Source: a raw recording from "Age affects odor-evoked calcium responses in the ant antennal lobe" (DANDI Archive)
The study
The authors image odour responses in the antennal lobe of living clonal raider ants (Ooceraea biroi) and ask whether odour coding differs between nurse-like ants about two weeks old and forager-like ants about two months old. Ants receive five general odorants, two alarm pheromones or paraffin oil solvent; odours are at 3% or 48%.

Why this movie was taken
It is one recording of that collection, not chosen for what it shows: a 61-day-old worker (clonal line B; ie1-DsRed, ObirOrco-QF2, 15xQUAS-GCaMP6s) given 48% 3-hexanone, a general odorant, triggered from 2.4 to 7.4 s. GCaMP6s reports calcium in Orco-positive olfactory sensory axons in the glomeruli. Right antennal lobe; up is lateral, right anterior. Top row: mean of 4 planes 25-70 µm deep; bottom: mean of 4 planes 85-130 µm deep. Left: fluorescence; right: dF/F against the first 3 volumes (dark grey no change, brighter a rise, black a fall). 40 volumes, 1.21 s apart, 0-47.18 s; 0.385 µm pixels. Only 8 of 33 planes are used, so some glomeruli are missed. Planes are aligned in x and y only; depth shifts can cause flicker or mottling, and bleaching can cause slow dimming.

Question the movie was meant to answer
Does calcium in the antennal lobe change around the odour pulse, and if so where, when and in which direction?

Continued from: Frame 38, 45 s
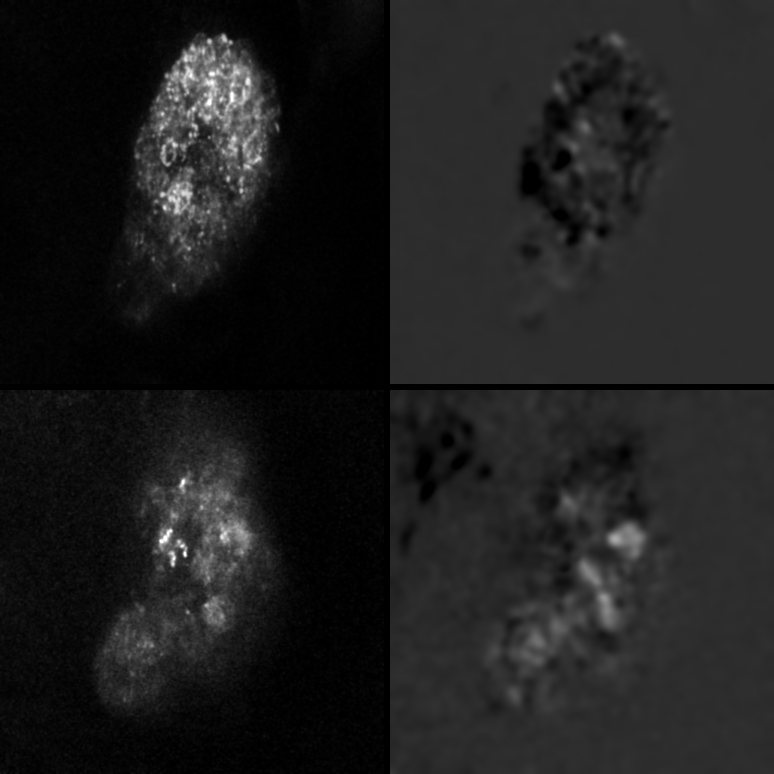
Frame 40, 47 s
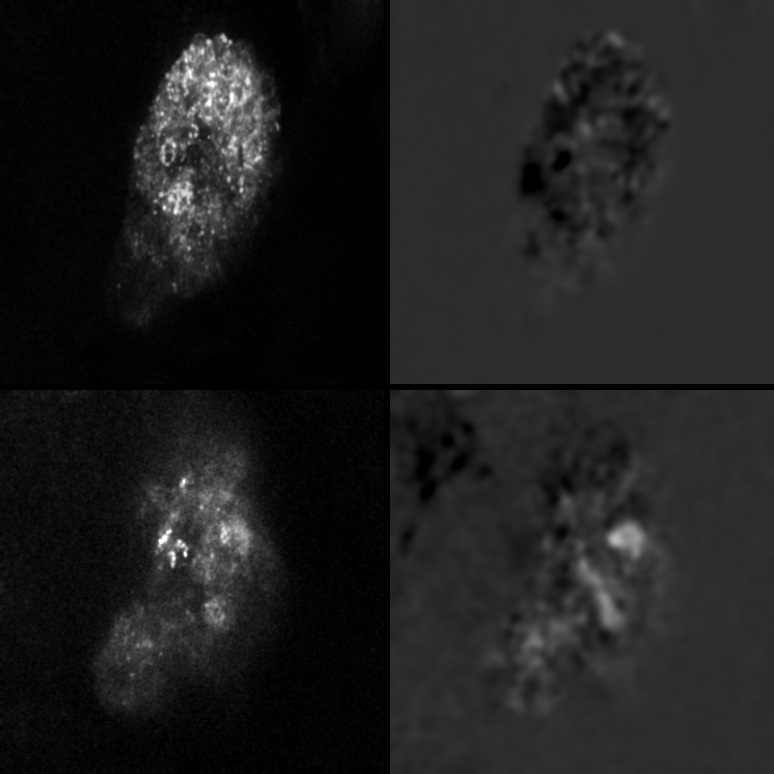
The deep sensory axons end the recording without fully recovering: almost 40 s after the 3-hexanone pulse, the strongest inputs still hold calcium above rest. The most anterior group rebounds from 45 s to about three-quarters of its 42 s level, so part of its weakening was movement and part may be slow recovery. The central-medial ridge remains a narrow, modest trace, and the posterior-medial compartment is close to rest and patchy.

The lateral group rises at 46 s as its edge dip vanishes, then both reverse by 47 s. This back-and-forth fits depth movement, not activity or inhibition. The darkest shallow posterior patches persist after deepening gradually since the odour, so they remain unexplained by a brief response.

Overall, 3-hexanone drove a selective, mainly deep calcium rise that started during the pulse, plateaued by 7-10 s and decayed unevenly, with no convincing odour-evoked fall. A second trial of this odour in the same ant gave nearly the same early pattern, whereas ethylpyrazine at the same strength raised chiefly one anterior group by 10 s. Airflow or solvent alone therefore cannot account for the broad core and posterior-medial response.

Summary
Orco-positive olfactory neurons carry odour input from the antenna to glomeruli in the antennal lobe, where calcium entry at their axon terminals drives transmitter release. GCaMP6s reports that calcium. The axons were at rest at 0 s. After the 3-hexanone trigger at 2.4 s, calcium began to rise about a second later, climbed steeply by 5-6 s and plateaued at 7-10 s in the anterior core, the posterior-medial compartment and a lateral group of the deep lobe. Shallow axons rose only modestly, at their posterior-medial end. From 10 to 16 s the pattern began to narrow: the posterior-medial compartment and central core declined while the most anterior group held or still gained. Later the core shrank to a central-medial ridge and the posterior-medial compartment faded to patches. The anterior group and the ridge were still above rest at 47 s, almost 40 s after the pulse. Lingering odour, differences in receptor sensitivity or adaptation, or slow calcium clearance could explain this. Abrupt reversals near 34 s and 44-47 s were mostly depth movement.

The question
Yes, calcium changes around the pulse, and the convincing change is a rise. It is mainly deep, in several separate groups of probable glomeruli, starting during the pulse, peaking in most groups around 7-10 s and decaying through 47 s. The frames at 0 and 10 s show the rise; those at 27, 36 and 47 s show the uneven recovery. No odour-evoked fall is convincing: lateral dips flicker with movement, and the shallow posterior dark patches outlast the response. A second 3-hexanone trial in the same ant gave nearly the same early pattern, while ethylpyrazine at the same strength raised chiefly one anterior group by 10 s, so solvent or airflow alone cannot explain the broad rise. Size varies between ants: of two others of the same age given this odour, one responded strongly and one weakly. The movie answers where, when and in which direction clearly for the large deep rise, but only partly for weak rises, for inhibition and for individual glomeruli.

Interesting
1. The most anterior group outlasts inputs that were at least as bright at 10 s: by 42 s it kept over half of its peak, the central core about a quarter. I am confident of the persistence, less so of its cause. A long-lasting rise at or beside this site also follows ethylpyrazine in the same ant, which hints at broadly tuned receptor neurons or slow calcium clearance rather than special sensitivity to 3-hexanone. A concentration series, measured odour clearance and antennal recordings would separate these.

2. Fibres outside the deep lobe nearly doubled in brightness at 4-5 s, then faded and had almost vanished by about 25 s. The same sequence occurs in the second 3-hexanone trial. Bleaching is unlikely, because the shallow lobe kept its brightness and the fibres were bright at the start of both trials. They may carry an odour response, or the ant may move when odour arrives and carry them out of the imaged depths. I am unsure which; a calcium-independent label in the same fibres would tell.

3. The intense resting clumps never clearly joined the response. They may be high-expressing axons tuned to other odours, or non-terminal axon segments; high baseline signal could also mask a small rise. I am fairly sure no large rise occurred. A structural label imaged alongside calcium, with a wider odour panel, would help.

